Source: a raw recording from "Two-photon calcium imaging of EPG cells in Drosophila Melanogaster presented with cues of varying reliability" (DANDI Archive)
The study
The authors ask how the reliability of cues shapes the head-direction signal, and how cues are combined and learned. EPG neurons are head-direction (compass) cells; their axons tile the protocerebral bridge, a row of glomeruli in which each half maps the full circle of directions.

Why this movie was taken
It is one of many recordings, not chosen for what it shows. A head-fixed adult female (60D05/GCaMP7f) walks on an air-supported ball while a bright stripe rotates around her in open loop, independent of her turns; stripe speed, direction and position are not in the file. The bridge runs across the frame. GCaMP7f brightens with calcium, a proxy for activity. Top: fluorescence, mean of 12 planes, so depth is lost. Bottom: same view, rise above each pixel's 20th percentile in the clip; leftover brain movement also shows there. 138 frames, 0 to 29.88 s, about 0.22 s apart, two volumes averaged per frame, motion-corrected in plane, smoothed, fixed contrast. The view is rotated and may be mirrored; scale not recorded. Recorded heading (0 to 27 s) stays between about -17 and 42 degrees, almost constant from 5 to 11 s.

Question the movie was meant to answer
Where in the bridge is EPG activity, and does it change over time while the stripe rotates and the fly turns or stays still?

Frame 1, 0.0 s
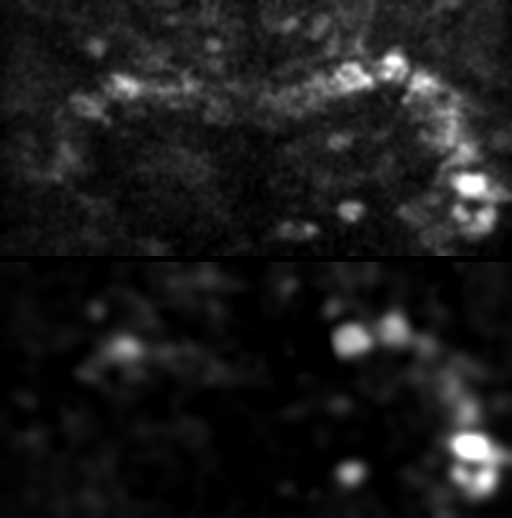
The compass neurons are holding a localized pattern of activity along the protocerebral bridge. From other work, each EPG cell has its dendrites in a wedge of the ellipsoid body and sends an axon to one bridge glomerulus. Local excitation and broad inhibition sustain a single bump on this ring, so the bridge normally carries two copies, one per half. Self-motion signals shift the bump as the fly turns, while visual ring neurons, which inhibit EPG cells through plastic synapses, tie it to visual landmarks. Here the stripe moves independently of the fly's turns, so the two cues can disagree, and the question is which one the bump follows, if either.

At the start, GCaMP7f reports raised calcium in two neighbouring glomeruli partway along one half and, more weakly, in one patch partway along the other, with the region around the midline near its own baseline. This fits paired bumps of unequal brightness, though uneven labelling or imaging depth could produce the difference. The strongest signal sits at the lateral end of the brighter half, and could be an outer glomerulus or neighbouring somata; the isolated round spots off the arc are probably cell bodies. One frame cannot show which cue sets this position.

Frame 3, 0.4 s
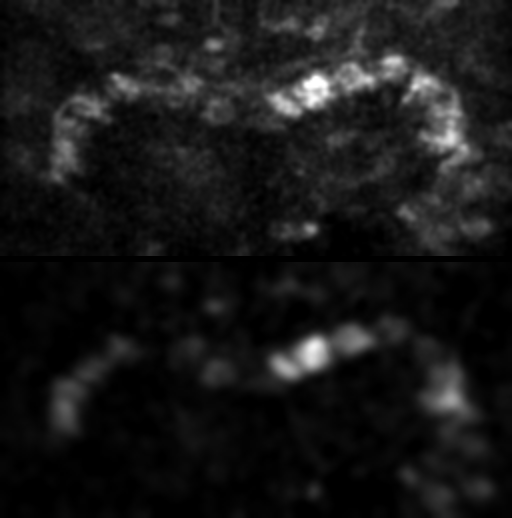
The compass bump is moving along the ring of directions. In the brighter half, peak calcium passes about one glomerulus toward the midline, mostly between 0.2 and 0.4 s: the two innermost bright glomeruli, which I count as first and second because the one nearer the midline is very dim, light up while the earlier pair dims. In the other half it shifts outward, leaving the mid-arc patch for the lateral end. Both copies therefore move the same way along the bridge, as expected when each half maps the same circle, and weaker signal at the opposite end of each half fits wrap-around. The dimming glomeruli probably reflect both falling activity and slow calcium and GCaMP clearance.

One glomerulus represents roughly 45 degrees, a large part of the heading range in the entire recording, so the stripe may be contributing, but its position is unknown.

The intense lateral spots, which I suggested might be an outer glomerulus, vanished by 0.2 s together with an off-arc spot; they were more likely somata briefly brought into view by brain movement.

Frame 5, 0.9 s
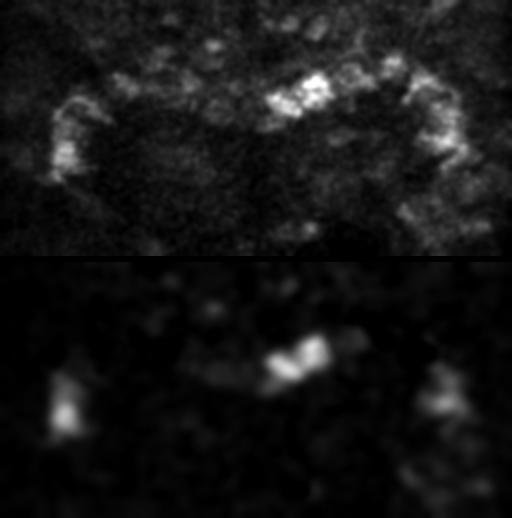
The compass network is finishing its shift and settling into a compact bump. In the brighter half, EPG terminals in the third glomerulus from the midline lose most of their signal by 0.7 s, while the innermost rises to match its neighbour. In the other half, the weak chain along the arc and the patch near the midline fade as the lateral end brightens strongly. From 0.4 to 0.7 s the pattern reorganizes; from then to 0.9 s it barely changes.

This fits one bump crossing the seam of the circular map. Its two copies lie at the medial end of one half and the lateral end of the other, with weaker wrap-around signal still at the first half's lateral end. Broad inhibition, probably including bridge-spanning Delta7 neurons, could suppress the flanks, though calcium and GCaMP decay also contributes. Because the copies are now closer in brightness, uneven labelling or depth alone cannot explain their initial inequality.

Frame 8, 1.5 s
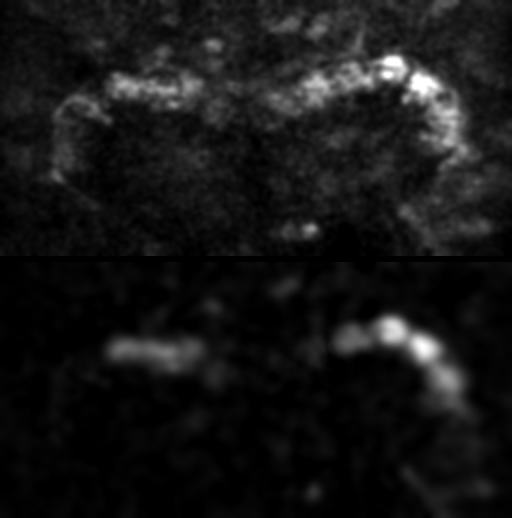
The compass bump crosses the seam of its circular map and runs on inward from the lateral end of the brighter half. By 1.1 s, EPG terminals in nearly every glomerulus of that half share moderate calcium, the sixth slightly ahead. By 1.3 s the innermost bright pair is fading while the third to sixth are about equal, and by 1.5 s activity is concentrated in the fourth and fifth. The other half loses its lateral peak while its medial and mid-arc terminals grow, so both copies move together. The state I called settling was therefore only a brief pause.

The order, lateral end first and then the fifth and fourth, continues the earlier direction of travel, so the bump more likely passed through the seam than turned back. It advances more than half the ring in about 0.7 s, more than the fly's entire recorded heading range, so her turning alone cannot explain this at normal gain. Probably visual input from the stripe pulled it, though internal instability is possible. Because nearly the whole half is briefly active, a jump to the far side is not excluded; a fast sweep blurred by GCaMP decay and volume averaging would look similar.

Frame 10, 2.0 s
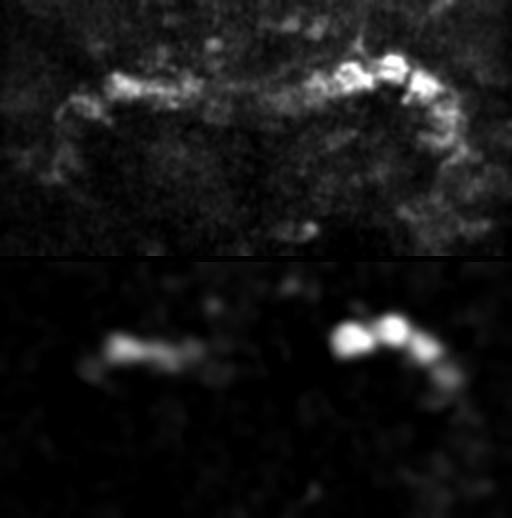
The compass bump is sliding smoothly around the ring, in the same direction as its first shift. In the brighter half, EPG terminals in the third glomerulus from the midline brighten strongly, mostly by 1.7 s. The fourth stays high while the fifth and sixth fade, so the peak moves roughly one glomerulus toward the midline. In the other half, activity shifts outward along the mid-arc patch, and the next lateral glomerulus begins to light up faintly. Neighbours recruited ahead while those behind fade suggest a travelling bump rather than a jump, with GCaMP decay lengthening the trail.

Together with the passage through the seam, this makes one-way travel over most of a lap. That fits the rotating stripe pulling the bump through visual ring neurons, though without the stripe's position, a turn could account for this latest step.

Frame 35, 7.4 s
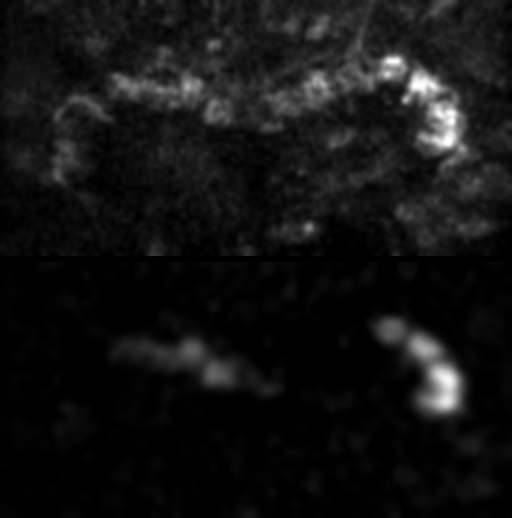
The compass bump keeps circling the ring while the fly's recorded heading is almost constant, so her own turning cannot be driving it; the rotating stripe, acting through visual ring neurons, is the likely driver. Between 5.5 and 7.4 s the bump makes about one lap. In the brighter half, activity passes from the lateral end to the third glomerulus by 5.7 s and the innermost bright pair by 6.3 s, when the other half's lateral end is lighting up. It then rebuilds at the brighter half's lateral end as the other half's medial glomeruli brighten.

Progress is uneven: the third glomerulus brightens within one frame and then lingers, so visual drive may pull the bump in steps. The brighter half's lateral glomeruli never fully quieten, perhaps a second, weakly suppressed site. The third glomerulus also peaks lower than at 2.0 s, possibly because EPG gain falls when the fly is less active; in other flies bump amplitude rises with rotational speed (PMC9729112).

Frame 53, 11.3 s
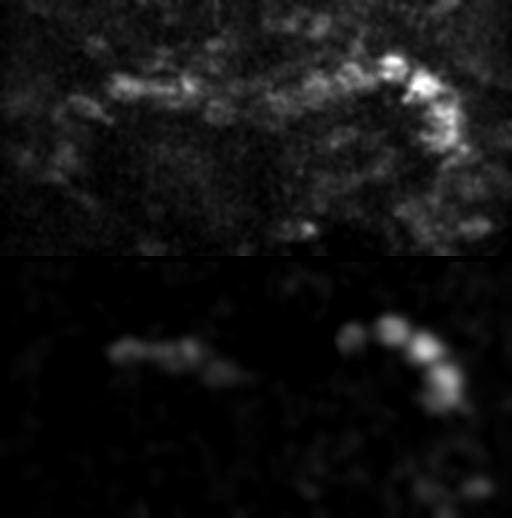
The compass bump completes another lap the same way round the ring, at nearly the same pace: the pattern from 9.4 s recurs, slightly further along, at 11.3 s. With recorded heading nearly constant until 11 s, this strengthens the case for the stripe as driver, though its speed is unknown. The similar patterns at 7.4 and 9.4 s fit one further lap.

In the brighter half, EPG terminals in the third glomerulus light up abruptly by 9.6 s, and activity reaches the innermost by 10.5 s, matched by the other half's lateral end. The lateral glomeruli then rebuild, and the peak reaches the fifth at 11.3 s while the fourth and third brighten.

The handover differs between laps. At 9.8 s the third and lateral glomeruli are active across a dim fourth, suggesting two competing sites, because calcium decay alone should not make the lateral site recover slightly. By 11.3 s neighbours are recruited more gradually, so the bump can apparently both jump and slide, perhaps as visual drive outruns or matches the network's own dynamics.

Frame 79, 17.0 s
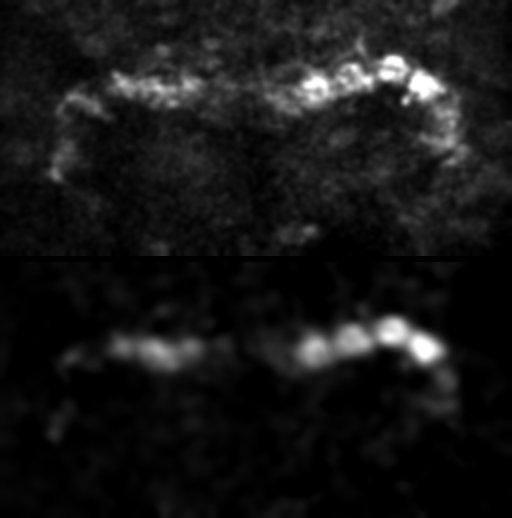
The compass bump still circles the ring in the same direction at about one lap per 2 s, so the unchanged pace points to a steady external driver, probably the stripe. In the brighter half, activity passes from the fifth glomerulus at 15.0 s to the third and fourth by 15.5 s, then the innermost pair by 16.1 s, while the other half's lateral end lights up.

The bump holds at the seam until 16.6 s, then crosses quickly: the lateral end brightens, nearly all glomeruli share activity at 16.8 s, and the fourth and fifth dominate by 17.0 s. This resembles 1.1 to 1.5 s, perhaps because the stripe passes a gap in the display and reappears. The broad spread still permits a jump.

EPG terminals now peak higher than at 11.3 s, perhaps because a more active fly raises gain. During the hold the lateral glomeruli are nearly silent, so the second site I proposed is not permanent.

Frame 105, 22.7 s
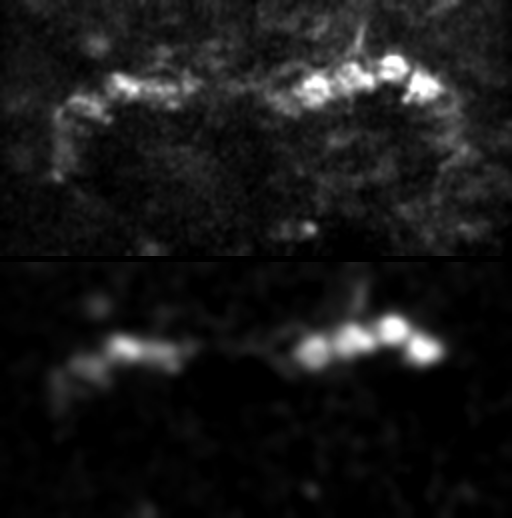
The compass network still keeps a beat of about 2 s, since the 20.7 s pattern recurs at 22.7 s, but the bump no longer completes a lap: it seems to swing back and forth over part of the ring. In the brighter half, activity in EPG terminals slides inward from the fourth and fifth glomeruli at 20.9 s to the innermost bright pair by 21.8 s, with the other half's lateral end lit by 22.0 s. The third to fifth then reignite together at 22.2 s while that pair stays active; by 22.5 s the second to fifth are similarly active, and by 22.7 s the outer two dominate. In the other half, terminals just inside the lateral end relight by 22.5 s as the mid-arc recovers. Pooled over both halves, the bump moves roughly 110 degrees one way, then most of the way back.

The glomeruli beyond the fifth stay at or below baseline throughout, unlike at 17.0 s, and so do the other half's most medial terminals. These map the same directions, so slight brain drift is an unlikely explanation, and travel through the seam, which I favoured earlier, does not fit here. A return sweep and a direct jump back would look alike through GCaMP decay. Probably a display gap (a comparable arena lacks the panel behind the fly; PMC9729112) or weak visual input to those directions lets the bump fall back when the stripe favours a site near its start.

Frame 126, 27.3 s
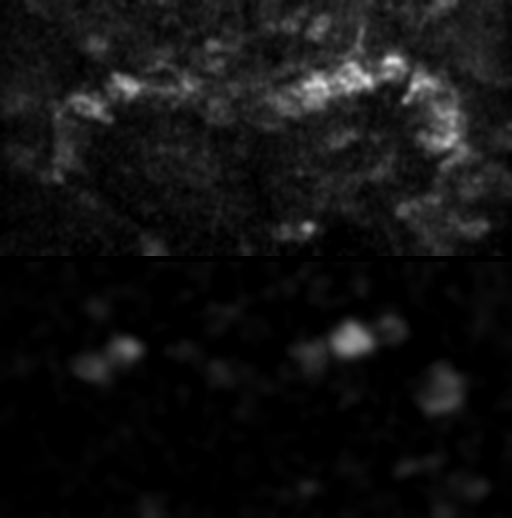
The compass bump now makes a whole lap in about 2 s, in the original direction, the 25.3 s pattern recurring at 27.3 s, so the external drive, probably the stripe, has kept its pace. Calcium in EPG terminals is weaker than at 22.7 s, most clearly as the bump re-enters the brighter half. Lower network gain, perhaps in a less active fly, could weaken the bump without slowing it.

This lap includes the directions silent at 22.7 s. In the brighter half, activity slides from the third glomerulus to the innermost bright pair by 26.0 s. The lateral end then grows as that pair fades and leads by 26.8 s, while the other half's activity moves from lateral to medial terminals. This supports travel through the seam here and argues against a visual map that permanently lacks those directions.

The next step is quick but not a clear skip: the fifth and fourth glomeruli light up at 26.8 s, and the third leads by 27.0 s as the fifth falls back and the lateral end lingers. That order fits a fast, weak slide, with a persistent lateral site probably reflecting the bump's own persistence against the visual drive.

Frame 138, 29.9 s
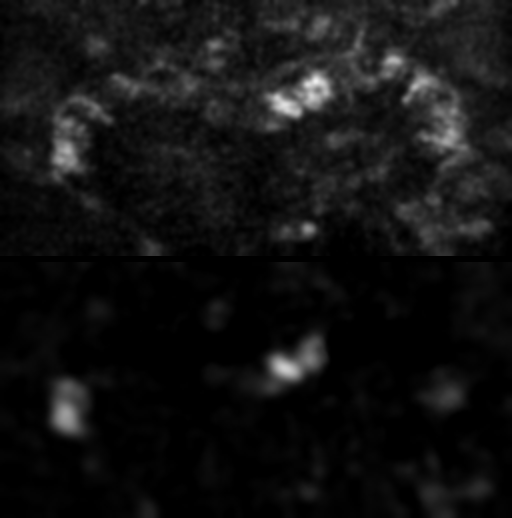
The compass bump completes one more lap of about 2 s in the same direction, the 27.9 s pattern recurring almost exactly at 29.9 s. Recorded heading ends at 27 s, so a turn cannot be excluded here, but the unchanged pace still favours the stripe as driver.

In the brighter half, EPG terminals at the lateral end take over from the fading innermost bright pair by 28.4 s. The fifth and fourth glomeruli join by 28.6 s, the third by 29.0 s, and the innermost bright one leads at 29.9 s. The other half's activity moves from its medial chain to its lateral end in step. This supports travel through the seam, in the same order as at 26.8 to 27.0 s but with the fifth and fourth held longer, and again the lateral end outlasts the fifth.

Calcium is low and spread out in both halves at re-entry, then rises and sharpens near the seam. Low gain alone, my suggestion at 27.3 s, therefore seems insufficient; visual drive probably also varies with direction.

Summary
EPG neurons hold heading as one bump of activity on a ring, copied into each half of the bridge. Local excitation and broad inhibition are known to sustain it; self-motion and visual ring neurons are known to move it. Here both copies moved together. When they circled, they went toward the midline in the brighter half and outward in the other. The kymograph, crossing the brighter half's second bright glomerulus, shows sixteen activations about 1.95 s apart, from 0.4 to 29.4 s.

The rhythm was constant but the path was not. The bump made full laps at 0 to 5 s and again after about 25 s. Between 5 and 11 s the brighter half's lateral glomeruli stayed active while activity still stepped through the rest. From about 17 to 24 s those lateral glomeruli, and the matching medial ones in the other half, fell nearly silent, and the bump swung back and forth over the remaining directions with little net circulation. Mean bridge signal near 8 to 11 s was roughly half that at 14 to 24 s, and it fell again afterwards. The steady rhythm suggests an external pacemaker, probably the stripe; the varying strength and path suggest changing network gain and changing influence of the visual input.

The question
The movie answers where and when clearly, but the cause only partly. Activity occupies matched patches in both halves and repeats its cycle every 1.95 s, by circling the bridge or by swinging over part of it. Compare the mid-to-lateral glomeruli of the brighter half at 1.5 and 7.4 s, its second to fifth at 22.7 s, and its innermost bright pair with the other half's lateral end at 29.9 s.

The rhythm continues from 5 to 11 s while heading is nearly constant, and the whole recorded range is only about 59 degrees, so turning cannot explain full laps at normal gain. Four other open-loop recordings strengthen the case for the stripe: their cycles last 3.8, 3.8, 3.8 and 5.7 s, close to two and three times this one, despite very different turning, and in another recording of this same fly the bump goes the opposite way. A closed-loop recording has no such sharp rhythm. Still, without the stripe's speed and position, locking to it cannot be shown directly, and constant heading does not prove the fly stood still.

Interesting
1. The rhythm separates from the strength and place of the bump. In the sampled glomerulus activations become dim and brief near 8 to 10 s, within the constant-heading period, yet keep their interval; the brighter half's lateral glomeruli stay strongly active then, so part of the change is a shift along the ring and part a fall in overall activity. In other flies bump amplitude rises with rotational speed (PMC9729112), so behavioural state may set gain while vision sets pace. The change is clear, the link to behaviour only moderate. Test: compare calcium with total ball movement and stripe phase across many flies.

2. The bump changes from circling to swinging and back, without losing the beat. Perhaps the stripe's hold over some directions weakens, through plastic ring-neuron synapses or a bump anchored by self-motion, so the bump is dragged part of the way and then returns or jumps back. Fairly sure that net circulation nearly stops at 17 to 24 s, since both halves agree; unsure whether the return is a sweep or a jump, since GCaMP decay and volume averaging blur it. Test: record stripe position, vary its speed, and image faster or with a voltage indicator.

3. In the sampled glomerulus, onsets are abrupt and regular, but durations vary, longest at about 14 to 25 s. Visual input may trigger arrival while network persistence sets departure, and a swinging bump that turns round near this glomerulus would also lengthen its activity. Fairly sure of the pattern, unsure of the cause, since indicator decay lengthens offsets. Test: deconvolve calcium, then weaken ring-neuron or Delta7 inhibition and compare onset and offset.

